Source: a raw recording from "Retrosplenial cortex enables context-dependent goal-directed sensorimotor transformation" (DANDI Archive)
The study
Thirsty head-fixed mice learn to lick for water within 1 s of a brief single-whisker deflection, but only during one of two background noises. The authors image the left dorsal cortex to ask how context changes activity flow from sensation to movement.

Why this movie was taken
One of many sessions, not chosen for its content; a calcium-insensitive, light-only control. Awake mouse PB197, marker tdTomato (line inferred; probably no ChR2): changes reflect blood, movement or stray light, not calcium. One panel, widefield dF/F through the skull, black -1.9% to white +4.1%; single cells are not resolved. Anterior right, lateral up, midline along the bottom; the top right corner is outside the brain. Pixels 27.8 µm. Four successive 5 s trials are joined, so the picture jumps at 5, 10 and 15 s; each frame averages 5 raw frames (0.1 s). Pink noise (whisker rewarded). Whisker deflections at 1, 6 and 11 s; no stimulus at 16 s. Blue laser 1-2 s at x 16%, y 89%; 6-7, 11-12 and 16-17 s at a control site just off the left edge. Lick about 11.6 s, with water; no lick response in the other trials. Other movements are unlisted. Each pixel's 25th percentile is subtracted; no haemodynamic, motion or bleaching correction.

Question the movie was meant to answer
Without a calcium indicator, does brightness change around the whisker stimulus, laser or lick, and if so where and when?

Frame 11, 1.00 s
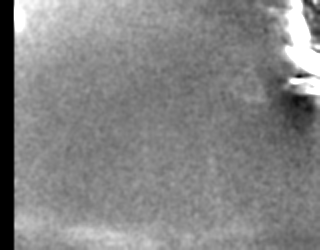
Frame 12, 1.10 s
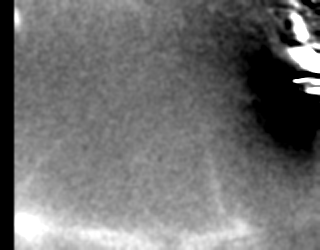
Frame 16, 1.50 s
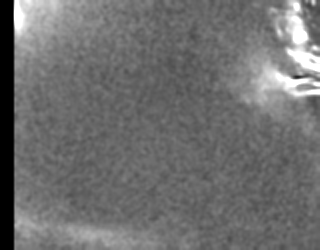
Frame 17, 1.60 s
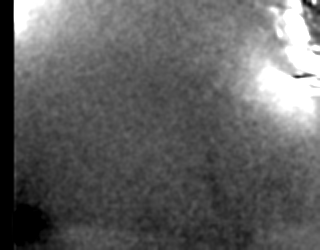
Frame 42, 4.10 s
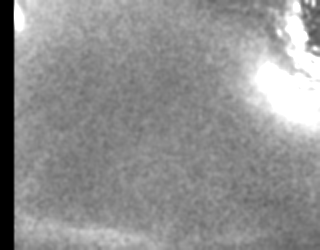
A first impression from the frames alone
Each whisker deflection is followed within about 0.1 s by a large frontal fluorescence drop without any calcium indicator. Seen: at 1.1, 6.1 and 11.1 s frontal cortex falls below the display minimum over a broad graded area, the outer edges flare, and the area recovers or overshoots 0.5-1.0 s after deflection. The laser-only trial shows a frontal excess at this time. Known: tdTomato does not report spiking, and functional hyperaemia normally needs several hundred milliseconds. Inference: a stimulus-triggered startle or orofacial movement displaces the brain or changes light collection. It falls in frontal territory and in the time window where a sensory-to-motor calcium signal would be sought, so it could cancel or distort real activity there.

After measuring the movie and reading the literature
Frontal dimming marks mouth movement, not whisker touch
In two mice whose red label cannot report nerve activity, the front of the imaged brain darkened 0.1-0.5 s after a cue in all seven trials with licking but in only two of six whisker trials without it, so it is most likely a movement artefact, although mouth movement itself could not be checked.

Mice in this task turn a whisker touch into a lick, and the calcium signals of interest reach frontal cortex within tenths of a second. This movie comes from a mouse thought to carry tdTomato, which cannot report spiking. The first reader saw frontal cortex darken after each of three whisker deflections.

What could not be tested comes first: no face video, raw frames or reflectance channel were available, so movement is inferred and its optics are unknown. And the claim that each touch causes the drop fails: in the five tdTomato movies opened, 7 of 11 whisker trials show it.

The darkening is real here. Frontal brightness falls by 1.8, 2.5 and 2.5 %, against a 0.6 % rise in the no-stimulus trial; clipping makes these underestimates. Two trials step down at 0.1 s; the third falls gradually, deepest at 0.5 s, just before the lick. In the second, brightness was already falling beforehand. The posterior midline brightens, and tissue outside the brain changes too.

Across two mice, 7 of 7 lick trials show the dip, including two after a tone with no touch; so do 2 of 6 whisker trials without a scored lick, both in this movie, and 0 of 6 no-stimulus trials. Lick trials differ from whisker-no-lick trials (p=0.001-0.009 across boxes and baselines); whisker-no-lick and no-stimulus trials do not differ detectably (p=0.08-0.20). Few trials, nested in few sessions, make this indicative. With a template from another session, lick maps correlate at 0.91-0.98, and this movie's two no-lick whisker maps at 0.89 and 0.96.

The best reading is an orofacial movement artefact. The dip precedes lick contact by 0.1-0.4 s, as jaw opening would; the paper's mean jaw latency is 103 ms. Several results cut against a pure licking account: the same map appears at three other times in no-lick trials, weakly in one further whisker trial, and one lick trial was unstable before the cue. General body movement, or startle in this movie's two trials, remains possible. Vessels brighten during the dip, which permits axial movement, defocus or blood-volume change. Laser light is excluded: on in trials without a dip, off in the movie with the largest dips. Frame averaging and baseline subtraction cannot create the dip.

The source paper appears to plot averaged tdTomato controls and says sensory activation is absent there; the passages read do not mention a dip. Its 120 ms window largely precedes jaw movement. The nearest opened paper names licking among the strongest drivers of brain movement and expects fluorescence to fall; what remains is this preparation's map and size. The suspicion of movement is well supported; causation by each whisker touch is not.

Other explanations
1) Whisker-evoked startle independent of licking (~12 %). For: two trials without scored lick, edge change within 0.1 s, weak matching map in one no-lick trial of PB198. Against: under 0.65 % in 4/4 whisker-no-lick trials elsewhere; 2/2 tone-lick trials show it.
2) Haemodynamic signal as main cause of the fast fall (~4 %). For: vessels brighten; vessel amplitude tracks slower cortical and midline signals (r -0.64, -0.76) but not the frontal box (-0.02). Against: one-bin onset in two trials and change outside the brain. May add the slow waves after 1.5 s.
3) Direct pull by the magnetic coil, which acts on a particle on the whisker (~1 %). Against: same map after tones, variable latency, absent in four whisker trials.
4) Blue laser (<1 %). On in all four trials including the no-stimulus trial without a dip; the movie without laser has the largest dips.
5) Processing. Averaging five raw frames gives 0.1 s bins, so it blurs onset but cannot make the dip; subtracting each pixel's 25th percentile is a constant; joins lie 1 s before the stimulus; clipping only hides depth. No projection. The excerpt matters: this clip was not random with respect to behaviour, and its 3/3 made the effect look whisker-locked.
6) Chance: slower dips occur spontaneously (5.3-5.9, 19.0-19.9 s) with a smaller, more anterior map.

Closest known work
Nearest: PMC12119086 (opened): GFP control; states that licking, chewing and locomotion onset are the strongest drivers of brain movement, and that such movement lowers apparent fluorescence. Differs: two-photon, window, visual/locomotion events. Left as new: only the widefield map and size of the dip in this preparation.
PMC13313688 (opened): same data; tdTomato control plotted by caption, dip not described in the text read.
PMC8285666, Esmaeili 2021 (opened at passages on tdTomato and jaw movement): widefield tdTomato control in 7 mice in a delayed whisker-to-lick task. Same: midline and frontal control signals. Differs: reports small positive signals, no clear whisker response, intrinsic-signal reading.
PMC8802326 (abstract only): facial and body motion drive signals in awake imaging.

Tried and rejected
Whisker specificity: rejected. Laser as cause: rejected. The frontal excess in the no-stimulus trial as a laser effect: unsupported, a smooth drift starting before the laser. Vessel profiles for in-plane shift: inconclusive; weak dark flanks may come from the high-pass filter, and reference frame 176 was nearly flat there, partly clipped. First template included its own trial (circular); replaced by a cross-session template. jRGECO1a movie: whisker -2.0 % with silencing, tone-lick +2.5 %; confounded by calcium. Searches found no report of this exact widefield pattern; a preprint opened for GFP controls had no match.

